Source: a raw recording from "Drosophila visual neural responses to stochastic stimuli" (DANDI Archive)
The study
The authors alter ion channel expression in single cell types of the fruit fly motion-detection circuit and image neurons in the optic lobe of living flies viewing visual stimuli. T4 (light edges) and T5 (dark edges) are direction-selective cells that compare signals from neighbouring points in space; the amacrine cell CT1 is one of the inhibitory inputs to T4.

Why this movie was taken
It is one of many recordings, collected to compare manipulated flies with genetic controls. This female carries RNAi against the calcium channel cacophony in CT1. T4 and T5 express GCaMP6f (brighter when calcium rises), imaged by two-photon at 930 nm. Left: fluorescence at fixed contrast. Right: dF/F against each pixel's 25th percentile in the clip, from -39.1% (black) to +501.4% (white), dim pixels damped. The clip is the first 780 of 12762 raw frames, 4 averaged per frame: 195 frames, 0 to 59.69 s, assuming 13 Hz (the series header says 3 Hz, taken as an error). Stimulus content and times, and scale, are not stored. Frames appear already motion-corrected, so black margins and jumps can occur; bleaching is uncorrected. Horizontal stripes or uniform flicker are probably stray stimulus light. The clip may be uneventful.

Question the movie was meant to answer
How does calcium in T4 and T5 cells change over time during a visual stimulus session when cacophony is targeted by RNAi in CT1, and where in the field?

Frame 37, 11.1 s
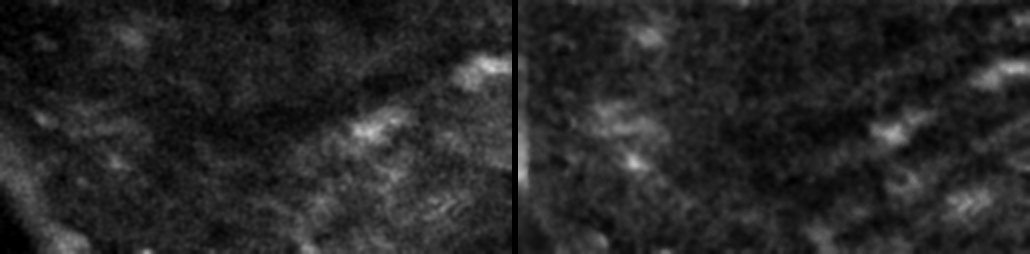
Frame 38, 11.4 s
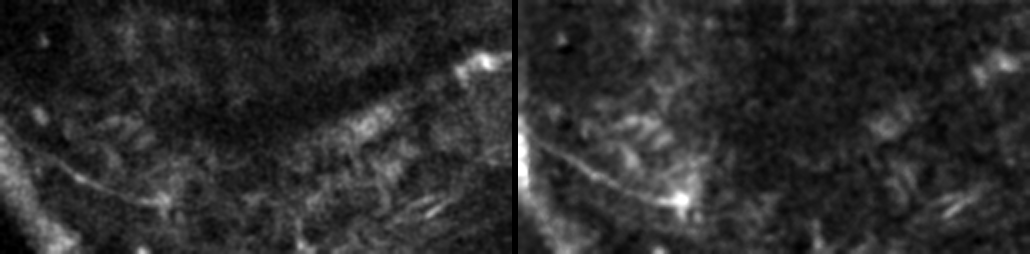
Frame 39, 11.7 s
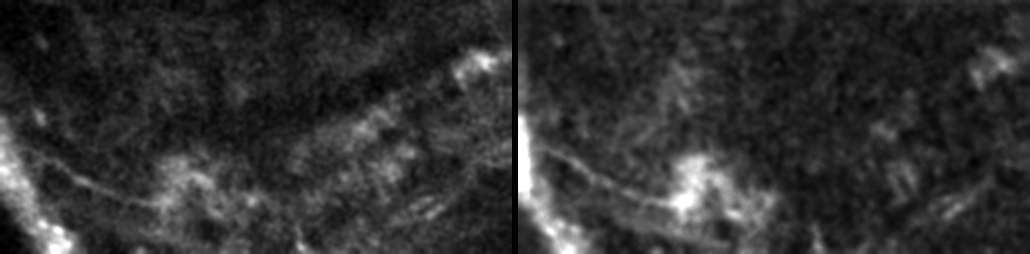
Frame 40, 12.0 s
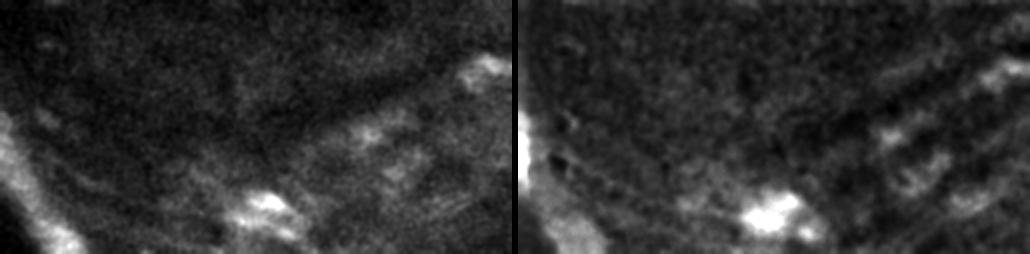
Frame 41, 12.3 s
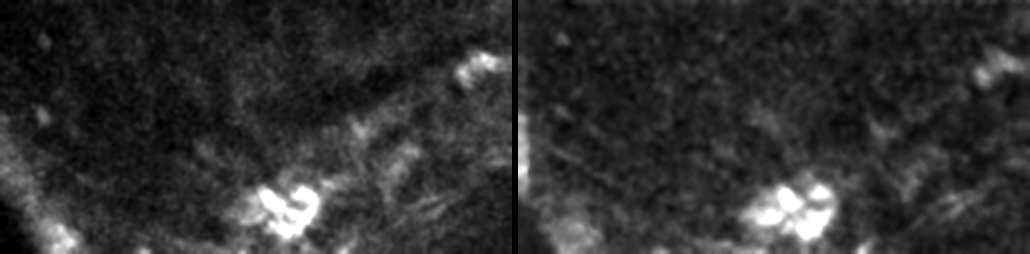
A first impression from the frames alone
Activity at the far end precedes the inward sweeps and follows the edgeward sweeps, in a near time-reversed order. Seen: before inward sweep 1 (11.1 s), a striated-band cluster fires at about 8-9.8 s and the lane-bordering stretches at about 10 s, although the sweep itself starts at the opposite tissue edge. Weaker striated foci appear at 22.5-23.1 s before sweep 2. Edgeward sweep 3 ends near 35.7 s and sweep 4 near 47.4 s. Lane-side foci at nearly the same distance along the neuropil follow them, at about 37-42 s and 47.1-49.8 s. One edge crossing one continuous map should not light the far end first and then restart at the near end. Inference: the far zone may be a second piece of retinotopic map (another layer, or lobula versus lobula plate) representing visual positions beyond the tissue-edge end, so its order reverses with stimulus direction. A second stimulus element, or a lasting response to luminance, is the main alternative. Striated foci also persist after sweeps 1 and 2, so the symmetry is incomplete.

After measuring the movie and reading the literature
Far-end patches light before and after waves
In one fly's motion-detecting brain area, patches at one end light up about two to three seconds before a wave runs towards that end and again after a wave runs away from it, and the early patches return in the next stimulus cycle, but whether the order is a true time reversal or a second map of the visual field could not be established.

T4 and T5 neurons report moving light and dark edges, and neighbouring cells view neighbouring points, so a moving edge draws a travelling wave. The first reader saw patches at the far end light before inward waves and after edgeward ones, in near time-reversed order.

The decisive test first. I fixed the mirror time from the waves and asked whether the far zone alone follows it. It did not beat other times in any of ten comparisons in five movies; three of ten passed a weaker position test. The claim of a time-reversed far zone is therefore not established. Stimulus logs and full-recording averages, which could settle it, are not available.

What is seen is narrower. In this fly a striated cluster peaks at frame 29 and lane patches at frame 35, before the light wave begins at frame 37; other lane patches light at frames 121-129, after the third wave. Around the two dark waves the patches are weak. The early event recurs one cycle later, at frames 188-194, with a far-zone match of 0.60, above all other lags tried. Far peaks sum to 155 frames against 154 for the waves, but other movies give 158-163.

All six movies share one cycle, and background, probably stray light, rises and falls as alternating light and dark edges would make it. The waves reverse as expected in nine of ten near-zone comparisons. That the same edge drives the far patches is inferred.

A second map piece is poorly supported. The striated cluster fires soon after the light epoch begins but late in the dark epoch (frames 29 and 86); one visual position should not. Far activity is also high late in epochs one and two, and a neighbouring patch stays bright for many seconds. Mixed position, onset and lasting responses fit best.

Across the five other movies, both light events are clear in one (a control, partly under motion repair), one event in two, none in one, and one is unusable. Controls show the early event, so the knockdown is an unlikely cause, but no group comparison is claimed.

Could processing produce it? Four-frame averaging, smoothing and the single imaging plane limit timing to about 0.3 s and may merge layers. Baseline division exaggerates dim pixels. None readily creates local, recurring transients; small shifts were measured. The 60 s excerpt gives one full cycle, which is the main weakness.

The nearest opened paper, PMC5582866, describes direction-tuned retinotopic layers, which explains the waves. Only the bracketing far-end foci remain undescribed in what I read; the source paper was unreadable.

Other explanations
1. Purely luminance, epoch-onset or lasting responses (about 25%). For: patch (201,80) fires just after the light ramp begins; patch (172,93) stays at +2.0 until frame 66; the failed reversal test. Against: post-sweep-3 foci start about 15 frames into the epoch and move from x~230 to ~195.
2. A distinct second, possibly folded map piece (about 8%). For: other4's early foci move x=238 to 172, opposite to the wave; order within main's far zone also reverses, on a few foci. Against; different epoch phases at one patch.
3. Second stimulus element or reflection (about 8%). For: other4's opposite movement. Against: one ramp per epoch in other3 and other5; no log.
4. Two full inverted maps through the optic chiasm (about 2%): anatomy known (PMC6797552), but they should light together.
5. Motion, focus or display artefact (about 2%): shifts near the events are at most 2 half-size pixels, and foci recur.
CT1 knockdown as cause: disfavoured, as two controls show early foci; three flies per group at most, so no group comparison is claimed.

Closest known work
Nearest opened: PMC5582866 (passages): T4/T5 in four direction-tuned lobula plate layers, retinotopic columns, ON and OFF edges. Same: explains waves and why opposite directions use different pixels. Differs: no far-end foci or wave order in passages read. Left as new: only the far-end foci bracketing the waves, described in a few flies.
PMC6797552 (passages): second optic chiasm anatomy, inverted medulla-to-lobula order. Differs: no function.
PMC5047565 (passages): T4/T5 terminal maps for motion directions; gratings, no timing along the map.
PMC8769539: search listing only, not opened.

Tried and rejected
Far-zone reversal with the near-zone sum fixed: 0 of 10 pass against other times, 3 of 10 against shifted positions. Blind search for the far-zone sum: best 168 in main. Far-zone correlations in a check (other4 0.67 and 0.63, other3 0.61 and 0.52, other2 dark 0.61) used windows that include the wave itself, so they do not test the foci; non-reversed won in other2 light, other5 light and dark, and main dark. other6: non-reversed slightly better over the whole width. Background as edge clock: contaminated by activity in main, other2 and other4. Quiet-window counts in a check are partly in-sample. Two scripts failed and were redone (34 and 38).

